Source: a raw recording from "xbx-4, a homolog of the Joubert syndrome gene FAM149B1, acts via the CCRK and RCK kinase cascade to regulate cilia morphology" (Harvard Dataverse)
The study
The authors examine XBX-4, the worm homolog of the Joubert syndrome protein FAM149B1, in sensory cilia. They film GFP-tagged XBX-4 in live wild-type worms and in mutants of dyf-18, which encodes the worm CCRK kinase, in AWA, amphid (head) and phasmid (tail) neurons.

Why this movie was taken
It is one of many recordings collected for kymographs and particle velocity measurements. The deposit also includes recordings filed as not moving or discarded, so movement should not be assumed. This one shows a wild-type tail at the phasmid cilia. Grey is XBX-4::GFP, expressed from the xbx-4 promoter (promoter and tag order inferred from the file name); dendrites and tissue autofluorescence may also appear. Single plane, one channel (488 nm), 512 x 512 px, 0.133 µm per pixel (field about 68 µm); 367 frames about 0.3 s apart, 0 to 110.1 s. No stimulus is recorded; age, immobilisation and body orientation are unknown. Display is lightly smoothed with fixed contrast, gamma 0.5 and no bleach correction; the brightest spots may clip. The stack was apparently motion-aligned before deposit, so shifting black borders and whole-image jumps or rotations can be artefacts.

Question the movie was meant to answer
Where is XBX-4::GFP in wild-type phasmid cilia, and does any of it move along them, and if so, how?

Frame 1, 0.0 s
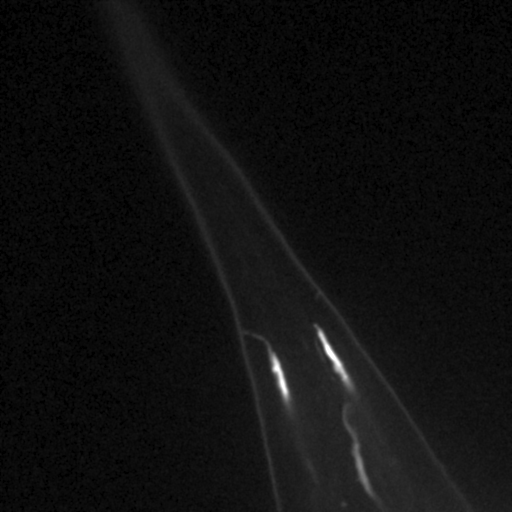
The two phasmids are paired sense organs in the worm's tail. In each, the PHA and PHB neurons send dendrites backward to two closely packed cilia, which sit in a channel formed by sheath and socket glia and sample chemicals through a cuticular pore. Cilia make no protein of their own, so intraflagellar transport (IFT) supplies them: in other work on worm cilia, kinesin-II and OSM-3 carry trains outward at about 0.7 µm/s along the doublet-microtubule middle segment, OSM-3 alone runs faster on the distal singlets, and dynein brings material back. Because CCRK-family kinases such as DYF-18 help regulate this transport, the question is whether XBX-4 rides it, diffuses or stays anchored.

At the start, XBX-4::GFP is strongly concentrated in both ciliary bundles, over roughly 7 and 10 µm, and much weaker in what are probably dendrites farther forward. That contrast suggests selective import or retention. The signal is uneven along each bundle, but the brightest parts may clip, and overlapping PHA and PHB cilia could add brightness. The thin process curving from one bundle to the body wall is probably the socket channel reaching its pore, which would put ciliary tips toward the tail end and bases toward the dendrites. One frame cannot show whether any XBX-4 is moving.

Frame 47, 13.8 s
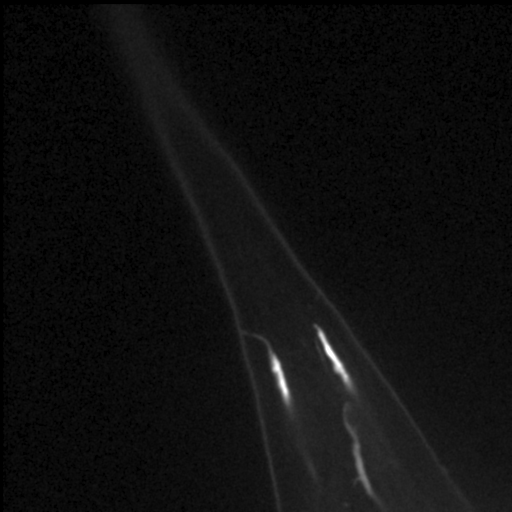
The longer ciliary bundle, the one without a visible socket channel, is carrying a small part of its XBX-4 toward the tip. In its outer third, faint patches pass outward one after another at roughly 0.8 µm/s, each only a few percent brighter than the shaft around it. That direction and speed fit anterograde IFT, which in other work moves at about 0.7 µm/s or faster, so some XBX-4 probably rides trains as cargo. I see no comparable return stream, though weaker retrograde trains could be lost in the bright pool.

Most XBX-4 stays in place. Both bundles keep the same length and pattern, including the bright swelling in the bundle with the visible socket channel, where no patches show a consistent direction. The large pool is therefore bound, exchanging locally, or a steady background against which a minor fraction is transported. A faint spur beside the process in front of the longer bundle comes and goes, more likely through small focus changes as the tail shifts than through remodelling.

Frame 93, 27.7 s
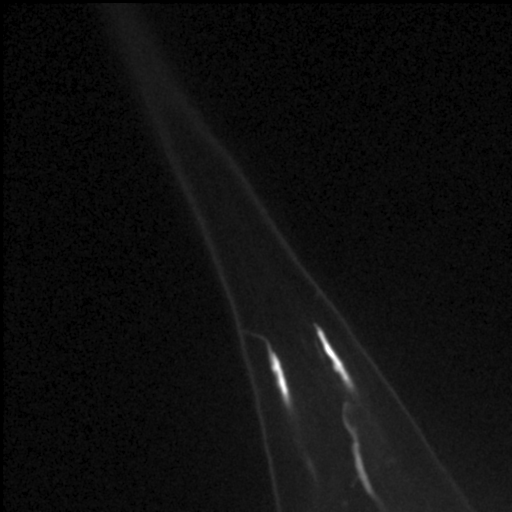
The longer bundle keeps sending faint XBX-4 patches outward at about 0.6–0.7 µm/s, one of the clearest crossing its outer third near 17 s. At its base-side taper another faint patch behaves differently. It sits about half a micrometre forward of a fixed bead, then slides nearly 1 µm toward the dendrite between about 24 and 28 s. That is slower than IFT and in the wrong direction for a departing train, so it could be membrane or vesicle-bound XBX-4 at the ciliary entrance, or a focus effect.

The main pool keeps its distribution. The bright lengths and the swelling in the bundle with the visible socket channel stay put. Diffusion should even out a micrometre-scale excess within about a second, so the lasting swelling probably marks local binding sites, a wider stretch of cilium, or overlap of PHA and PHB.

A faint strand beside the distal part of the longer bundle also persists; it could be a second cilium partly separated from its neighbour, or the edge of the glial channel. The socket channel dims slightly, more likely through focus than XBX-4 loss.

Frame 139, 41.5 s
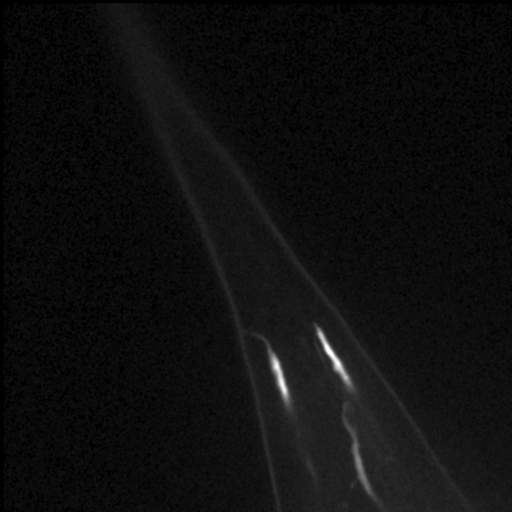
The longer bundle still moves a little XBX-4 outward, but the evidence is thinner here because the tail jolts around 29–31 s. The best example is a faint patch that runs toward the tip near 36–38 s at about 1 µm/s or slightly more. At this bundle's base-side taper, the faint patch that had shifted toward the dendrite drifts back by about 0.8 µm by 34–37 s, then creeps forward again. This slow back-and-forth is unlike a train running along the axoneme and fits loosely held material at the ciliary entrance, or a focus effect.

The bulk of XBX-4 is not redistributed: both bundles keep their bright extent and the swelling stays fixed, having outlasted the time an IFT train needs to cross the cilium.

The probable dendrite leading to the bundle with the socket channel fades slightly, through focus or mild bleaching. The hooked process in front of the longer bundle does not visibly join its base. It may be a dendrite looping out of focus or, as a guess, the dendrite of PQR, a ciliated oxygen-sensing neuron that runs back into the left phasmid [PMC3176756].

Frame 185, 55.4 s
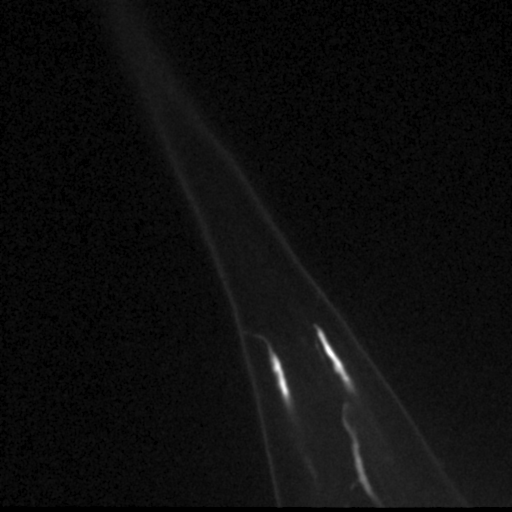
XBX-4 patches again run outward in the longer bundle, at about 0.8 µm/s on average. A clear one near 49 s covers roughly a micrometre of the outer shaft in about a second, which supports anterograde IFT of a small fraction. Baseward movement does not stand out, and the bundle with the visible socket channel shows no consistent direction. The wandering patch at the longer bundle's base moves back about 0.7 µm to the fixed bead near 46 s and is not separable from it afterward.

The large pool holds its place, with the swelling unmoved, but the base-side parts of both bundles have started to dim more than the shafts.

The probable dendrite behind the bundle with the visible socket channel now looks more continuous, most likely through focus. A very faint line also continues forward from the longer bundle's base, beside the hooked process. This makes it a better dendrite candidate than the hook.

The curved channel is only a little brighter than the body-wall cuticle, so part of its signal may be autofluorescent lining rather than XBX-4. Thin ciliary tips with little XBX-4 could look the same.

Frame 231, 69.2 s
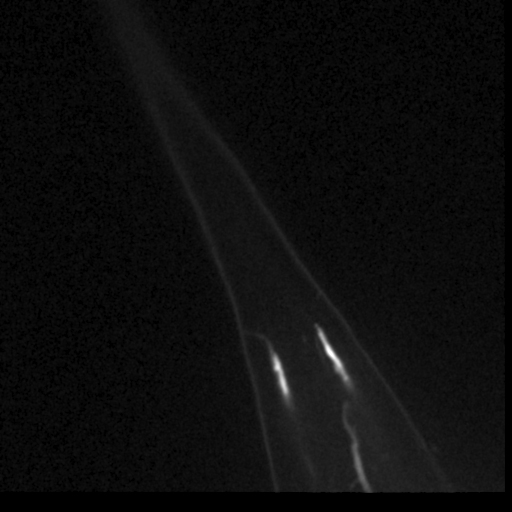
Outward XBX-4 traffic in the longer bundle is at its clearest in this interval. One broad patch moves toward the tip near 62 s, and a narrower one runs about 1.7 µm from 66.5 to 68 s, close to 1 µm/s. In other work kinesin-II and OSM-3 share the middle segment and OSM-3 alone drives the distal segment faster [PMC3555962]. A speed near 1 µm/s in the outer shaft therefore suggests that OSM-3 does much of the pulling here, though no motor is labelled.

At the same time both ciliary bases fade sharply. The base-side parts of the bundles lose roughly a fifth to two fifths of their signal, while the bright middle of the longer bundle barely changes, although clipping may mask part of its loss. The bases also blur slightly, the nearby dendrites weaken, and the point at the longer bundle's outer end begins to brighten. That pattern fits a tail tilting through the focal plane on top of bleaching better than XBX-4 leaving the cilia. The fixed swelling and bead keep their positions, so most XBX-4 remains a retained pool.

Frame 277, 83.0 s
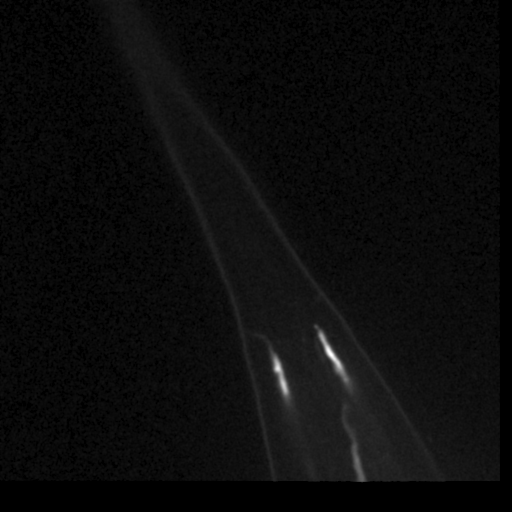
The longer bundle goes on sending faint XBX-4 patches outward at about 1 µm/s, for example near 71, 76 and 82 s, without a matching baseward stream. Most XBX-4 is still stationary: the swelling in the bundle with the visible socket channel and the bead near the longer bundle's base keep their places. The bead stands out because it holds position while the shaft around it dims.

The longer bundle's outermost point brightens by about a third while its shaft and base dim. XBX-4 delivered by outward trains could be collecting at the tip. A tilt that brings the tip into focus and takes the base out is more likely, because the base blurs as it dims. The distinction matters because, in mammalian cilia, kinases activated by CCRK help IFT trains turn around at the tip [PMC11412320]. If XBX-4 supports DYF-18, as this study's design suggests, both its shaft pool and its delivery toward the tip could serve that role, though that is a guess.

The hooked process dims while keeping its shape, through bleaching and defocus.

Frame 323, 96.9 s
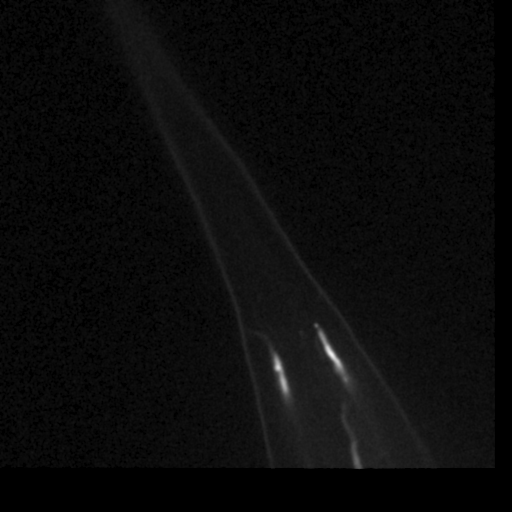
Both cilia lose a good deal of visible XBX-4::GFP in this interval without changing its layout. Most of the shafts dim by about 10 to 25% and the base-side parts by about a quarter, and the hooked process fades too. Loss shared by separate structures fits bleaching, with defocus adding to it at the bases, better than XBX-4 leaving the cilia. Because the cilia and dendrites are probably illuminated together, this dimming cannot show how fast XBX-4 exchanges; bleaching one stretch of cilium and watching for recovery would test that.

In the longer bundle the remaining patches still tend to move outward at roughly 0.9 µm/s, but the signal is weaker and the tracks less certain than before. The swelling and the bead near the longer bundle's base stay put, the bead perhaps marking one neuron's ciliary base or PHA–PHB overlap. The point at the outer end brightens again, by about 30%, against the general fading. Better focus at the tip is the simplest cause, but a small tip pool fed by outward transport is possible.

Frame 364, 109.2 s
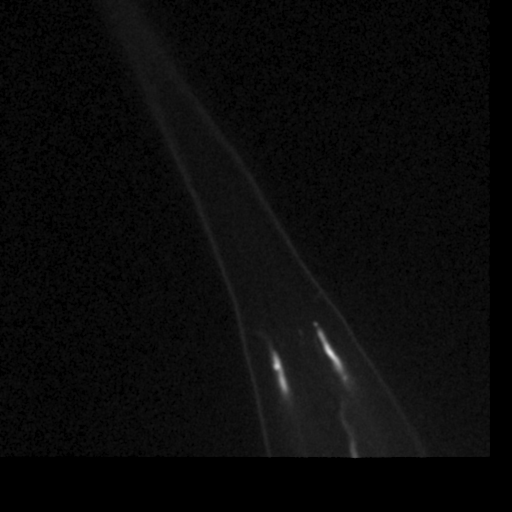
Both ciliary bundles keep XBX-4 concentrated along the shafts and weak in the probable dendrites, but with much less fluorescence than at the start. Roughly half to two thirds of the shaft signal and about three quarters of the signal at the bases is gone, while the hooked process and even the cuticle have lost about half. Bleaching therefore explains much of the decline, with defocus taking the bases further.

The swelling has kept its place for about 109 s, many times the IFT transit time, so it is a lasting feature of that bundle. The bead near the longer bundle's base and its outer point also stay put, and the point no longer brightens. Faint patches in the outer shaft still tend to travel outward at about 0.8 µm/s, though they are harder to see. The simplest reading is two populations: a large retained pool, bound or exchanging locally, and a minor fraction carried tipward at IFT speed. How that fraction returns is not resolved; dynein-driven trains or diffusion could both be hidden by the pool.

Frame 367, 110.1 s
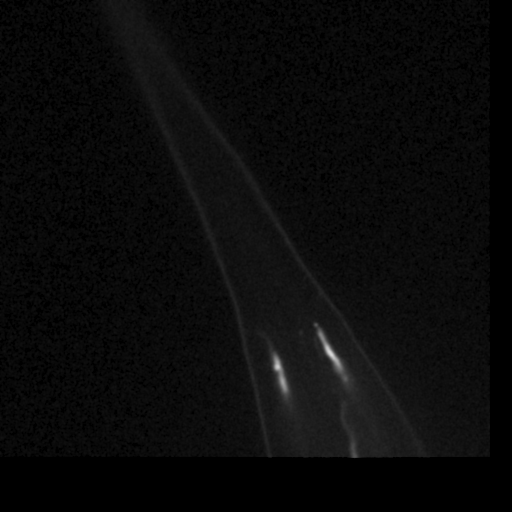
Both ciliary bundles keep their XBX-4 in place through this last 0.9 s. The swelling, the bead near the longer bundle's base and its outer point do not shift, and the remaining socket channel does not change beyond noise. A train at 0.7 µm/s would advance about 0.6 µm here and one driven by OSM-3 alone about 1 µm, but patches this faint need several seconds of continuous travel to be told from flicker. This stretch alone therefore says nothing against transport.

The bright, lasting features are not moving trains. They belong to the retained pool that holds most XBX-4 in this wild-type tail. Over the recording as a whole, a smaller fraction moves from base toward tip in the outer part of the longer bundle at about 0.7–1 µm/s, as expected of anterograde IFT cargo. Whether it returns by IFT, and whether the shorter bundle carries it too, remains open.

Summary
The phasmid neurons PHA and PHB sense chemicals through cilia that must import all their protein. In other work, kinesin-II and OSM-3 carry IFT trains outward and dynein returns them. Here XBX-4::GFP is concentrated along two ciliary bundles, about 7–8 and 10 µm long, and is much weaker in the probable dendrites, which suggests selective import or retention. Most of it stays put: the swelling in the bundle with the visible socket channel and a bead near the longer bundle's base keep their places to within a few tenths of a micrometre for 110 s. Against this pool, the longer bundle carries faint patches toward its tip at about 0.7–1 µm/s. Between about 12 and 46 s a further faint patch at its base wanders back and forth over about 1 µm. By the end the shafts have lost roughly half to two thirds of their signal and the bases about three quarters. The hooked process and cuticle lose about half, so bleaching explains much of this. The extra loss and blurring at the bases, while the longer bundle's outer point brightens, fit a tail tilting through focus better than XBX-4 leaving. The simplest model is a large retained pool, bound or exchanging locally, plus a minor fraction transported outward.

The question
Location is clear: XBX-4::GFP fills much of both ciliary shafts and is weak in the probable dendrites throughout. Some of it does move. In the outer part of the longer bundle, roughly 1.5 to 4 µm from the tip, patches a few percent brighter than the shaft run from base toward tip. Outward movement dominates through most of the recording, with clear examples near 17, 49, 62 and 67 s, and a signal 1 µm nearer the tip arrives about 1.5 s later. The typical 0.7–1 µm/s fits anterograde IFT, and another wild-type tail from this study shows similar outward movement. The hooked process and cuticle show none, which argues against a drift artefact. Return movement is not resolved. The shorter bundle shows no consistent direction, but trains only a few percent brighter than its pool would have been missed. No motor is labelled, so transport by kinesin-2 is inferred from speed and direction.

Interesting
First, neither bundle has a bright spot at its base; the signal peaks along the shaft and tapers toward the dendrite. Many IFT proteins accumulate at the ciliary base in other work, so XBX-4 may ride IFT but be held mainly in the shaft. Confidence is moderate, because defocus could dim the base. A transition-zone marker imaged through depth would test it.

Second, moving and fixed XBX-4 share the longer bundle. The fixed swelling and bead could be local binding sites, or overlap of PHA and PHB; the moving patches may be cargo that exchanges with that pool. I am confident of both behaviours but not of the exchange. Bleaching the outer shaft of one labelled neuron and following refilling would test it, and would show whether the brightening point at the tip is delivery or focus.

Third, the hooked process is brighter than the probable dendrites and does not visibly join a bundle. It might be the dendrite of PQR, which runs back into the left phasmid [PMC3176756], and worms lacking xbx-4 show behaviour consistent with defective PQR cilia [PMC13126320]. Confidence is low because a phasmid dendrite could loop out of focus. A PQR marker and a depth stack would test its identity.

